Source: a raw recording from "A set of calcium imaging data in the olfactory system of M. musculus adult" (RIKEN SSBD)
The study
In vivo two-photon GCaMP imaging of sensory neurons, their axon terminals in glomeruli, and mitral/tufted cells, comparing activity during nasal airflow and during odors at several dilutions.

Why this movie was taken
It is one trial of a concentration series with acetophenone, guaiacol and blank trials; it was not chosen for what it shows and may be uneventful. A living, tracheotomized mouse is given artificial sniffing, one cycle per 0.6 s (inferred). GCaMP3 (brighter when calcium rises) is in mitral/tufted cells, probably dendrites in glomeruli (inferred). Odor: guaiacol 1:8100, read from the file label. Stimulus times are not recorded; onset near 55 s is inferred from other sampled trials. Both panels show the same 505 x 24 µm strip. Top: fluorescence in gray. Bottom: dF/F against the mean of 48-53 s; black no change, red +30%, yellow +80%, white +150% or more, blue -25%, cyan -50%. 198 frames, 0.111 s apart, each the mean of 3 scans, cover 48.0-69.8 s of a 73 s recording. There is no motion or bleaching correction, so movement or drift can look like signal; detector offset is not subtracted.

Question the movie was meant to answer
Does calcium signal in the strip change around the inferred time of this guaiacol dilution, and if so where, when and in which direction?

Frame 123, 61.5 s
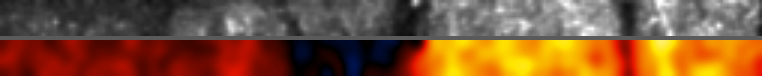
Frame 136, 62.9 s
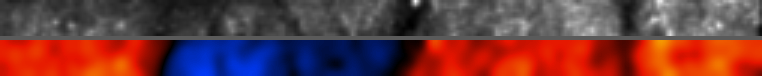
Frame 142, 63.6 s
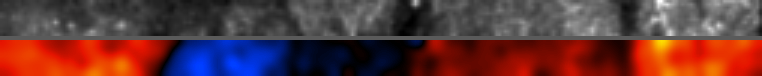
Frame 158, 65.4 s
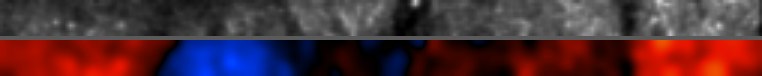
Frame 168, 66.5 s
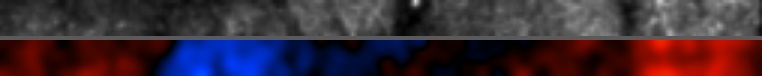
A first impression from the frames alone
One glomerulus flips from odor excitation to suppression that outlasts every neighbouring odor response. Seen: tufts that peaked at 45-47% near 59-60 s fall through baseline within about 0.2 s after 61.5 s, then stay roughly 6-19% below their mean to the end, with a smaller sniff swing. The dim end, far end and tufts between the gaps lose most of their excitation by about 66.5-67.7 s, but the low state does not visibly recover. Its troughs also lie below the pre-odor troughs, so a tonic part of the signal is lost as well as sniff peaks. Inference: if inhibition from the excited neighbours held it down, it should fade as they do. An intrinsic after-effect, such as adapted receptor axons, lasting presynaptic inhibition or a slow potassium current, fits better. Post-odor suppression itself is known; the mismatch in duration is the interesting part.

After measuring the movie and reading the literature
Smell unit goes quiet after its own excitation
In one mouse's olfactory bulb, a smell-processing unit excited by guaiacol dropped below its resting level within about a second of the odor's apparent end and had recovered only about a fifth of the way by the end of the movie, and it did the same in the other guaiacol trial but not in the two acetophenone trials or the blank.

No test of cause could be run: the files opened contain no axon, glutamate, drug, calcium-independent or longer recordings. What follows is a pattern in five trials of one mouse.

The strip crosses several presumed glomeruli seen through mitral/tufted dendrites, each fluctuating with the artificial sniff. Guaiacol 1:8100 excites the dome-shaped one (B). Near 61.5 s, the apparent end of the odor, B falls from +29% through baseline within about 0.3 s, reaches -18% by 62.3 s and stays low to the end. The drop fills the dome, exceeds anything after 62 s in the blank, and is not lateral motion. Averaging and blur are unlikely causes, since the gray panel shows it too; focus was not measured. Sniff swing falls from 17 to 7 points.

Two parts of the claim are overstated. B's depth shrinks by 22% and its sniff swing partly returns. And A and E are still +10% and +7% at the end, although D has reached baseline. Loss of a separate tonic component is not demonstrated.

In the other trials, B dips again after guaiacol 1:100 (2 of 2 guaiacol trials), but has no lasting dip after acetophenone, which suppresses it (0 of 2), or in the blank (0 of 1). Neighbour C dips in 3 of 4 odor trials, all of which excite it, including acetophenone 1:2700, when little else in view is excited. In all, 5 of 6 excited trials of B and C dip, and 0 of 8 of A, D and E. Dip depth goes with resting sniff swing (rho -0.82, non-independent points), not with size of excitation (rho 0.39, p 0.17).

Neighbour inhibition is not excluded. In the main movie B's recovery mirrors the neighbours' decay (-0.83 to -0.86), though it recovers only 22% while they lose 73-100%. In guaiacol 1:100, A rises and D and E are flat while B and C recover. I therefore favour, at about 50%, an after-effect confined to B and C, perhaps loss of their resting airflow-driven input. Adapted sensory neurons, reduced axonal release, a postsynaptic current, or inhibition from glomeruli outside the strip all remain.

The source paper could not be found; the file name suggests its Figure 6 or S6 may plot this series. Nearest in print is PMC8059884: biphasic and suppressed glutamate input to mitral/tufted dendrites. What is left is the duration, the odor dependence within one territory and the comparison with neighbours: a new case of a known kind.

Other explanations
1. Inhibition from excited neighbours, about 25%. For: A jumps as B falls at 61.5-62.3 s; in the main movie B correlates at -0.84, -0.83, -0.86 with A, D, E; neighbours stay +34 to +55% in guaiacol 1:100. Against: in 1:100 B correlates +0.77 with A; neighbours lose 73-100% in the main movie while B recovers 22%; C after acetophenone 1:2700 has little excited around it in view; in acetophenone 1:100 B recovers while C is still +66 to +42%. Glomeruli outside the 24 µm strip and slow GABA-B or dopamine effects are not tested.
2. Lingering odor acting as an inhibitor, about 12%. For: in guaiacol 1:100 A, D and E stay raised to the end, suggesting residual odor. Against: in 1:8100 neighbours fall by 73-100% while B recovers 22%, and B is excited by 1:8100.
3. Mitral/tufted after-hyperpolarization or intraglomerular presynaptic inhibition: members of the favoured class, not separable here.
4. Movement, focus or bleaching, about 3%. Against: small lateral shift, abrupt onset, territory-shaped edges, opposite sign in A, repeat in guaiacol 1:100, flat blank. Focus was not measured independently.
5. Display, averaging or blur, about 2%. The three-scan mean and 4 µm blur could mix edges or flatten sniffs but cannot create a drop in the middle of a dome wider than 50 µm beside rising A; the gray panel, which does not use that blur or baseline division, shows it too (B core -30% then -24%, black level unknown). The 48-53 s reference cannot explain it: B was at -1% at 53-55 s. The excerpt does matter: it ends at 69.8 s, so full recovery time is unseen.
6. Airflow change at valve switching, under 5%. The blank shows a -6.5% dip in B at 58-61 s, gone by 62-64 s.

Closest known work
Nearest opened: PMC8059884, glutamate and calcium imaging of mitral/tufted dendrites. Same: biphasic excitatory-then-suppressive glutamate responses (3.5% of glomerulus-odor pairs); suppressed mitral/tufted calcium usually with reduced glutamate; authors name sensory neuron adaptation, receptor-level inhibition and reduced external tufted drive as possible causes. Left as new: a dip lasting at least 7 s after the odor, its occurrence in the same territory after one odor but not another, and the comparison with neighbours; none of these was in the passages read.
Papers were read as passages around chosen words, not in full.
PMC4585128 (opened): 30 s odor reduces later glomerular responses for minutes, attributed to the periphery. Same: lasting glomerular after-effect. Differs: evoked responses, not resting sniff-driven signal.
PMC11908152 (opened): non-monotonic concentration responses of mitral/tufted glomeruli from intra- and interglomerular inhibition. Relevant to B's decline at 1:100; post-odor period not covered in the passages read.
PMC13116878 (opened): resting glomerular activity depends partly on airflow and sensory neuron spiking; supports a resting drive that could be lost.
PMC6397952 (opened): mitral/tufted cells encode concentration decrements; adaptation proposed. Differs: spikes, sniff timescale.
PMC4672005 (opened): adaptation shifts responses toward those for lower concentration; no post-odor suppression in the passages read.
PMC7335155 (opened): antagonism at sensory neurons, not after-effects.
PMC3578271, PMC4219419, PMC5890244 (opened): no matching result in the passages searched.
PMC6597857, PMC6306510 (abstracts only): sniff-linked dynamics.

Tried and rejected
Opening trial _32 for another guaiacol dilution was refused as not listed. Lateral movement and texture loss were checked and rejected as the cause. The gray-panel dF/F inflates percentages through its black level and was kept only for timing and as a cross-check. 'No recovery' was rejected. 'Every excited glomerulus dips' was rejected: 9 of 14 excited territory-trials do not, and depth does not follow excitation size. 'B is decoupled from its neighbours' was weakened: it holds in guaiacol 1:100 but correlations in the main movie are -0.83 to -0.86. Absolute baseline brightness as a test of carry-over between trials was dropped because each movie's contrast scaling is unknown.

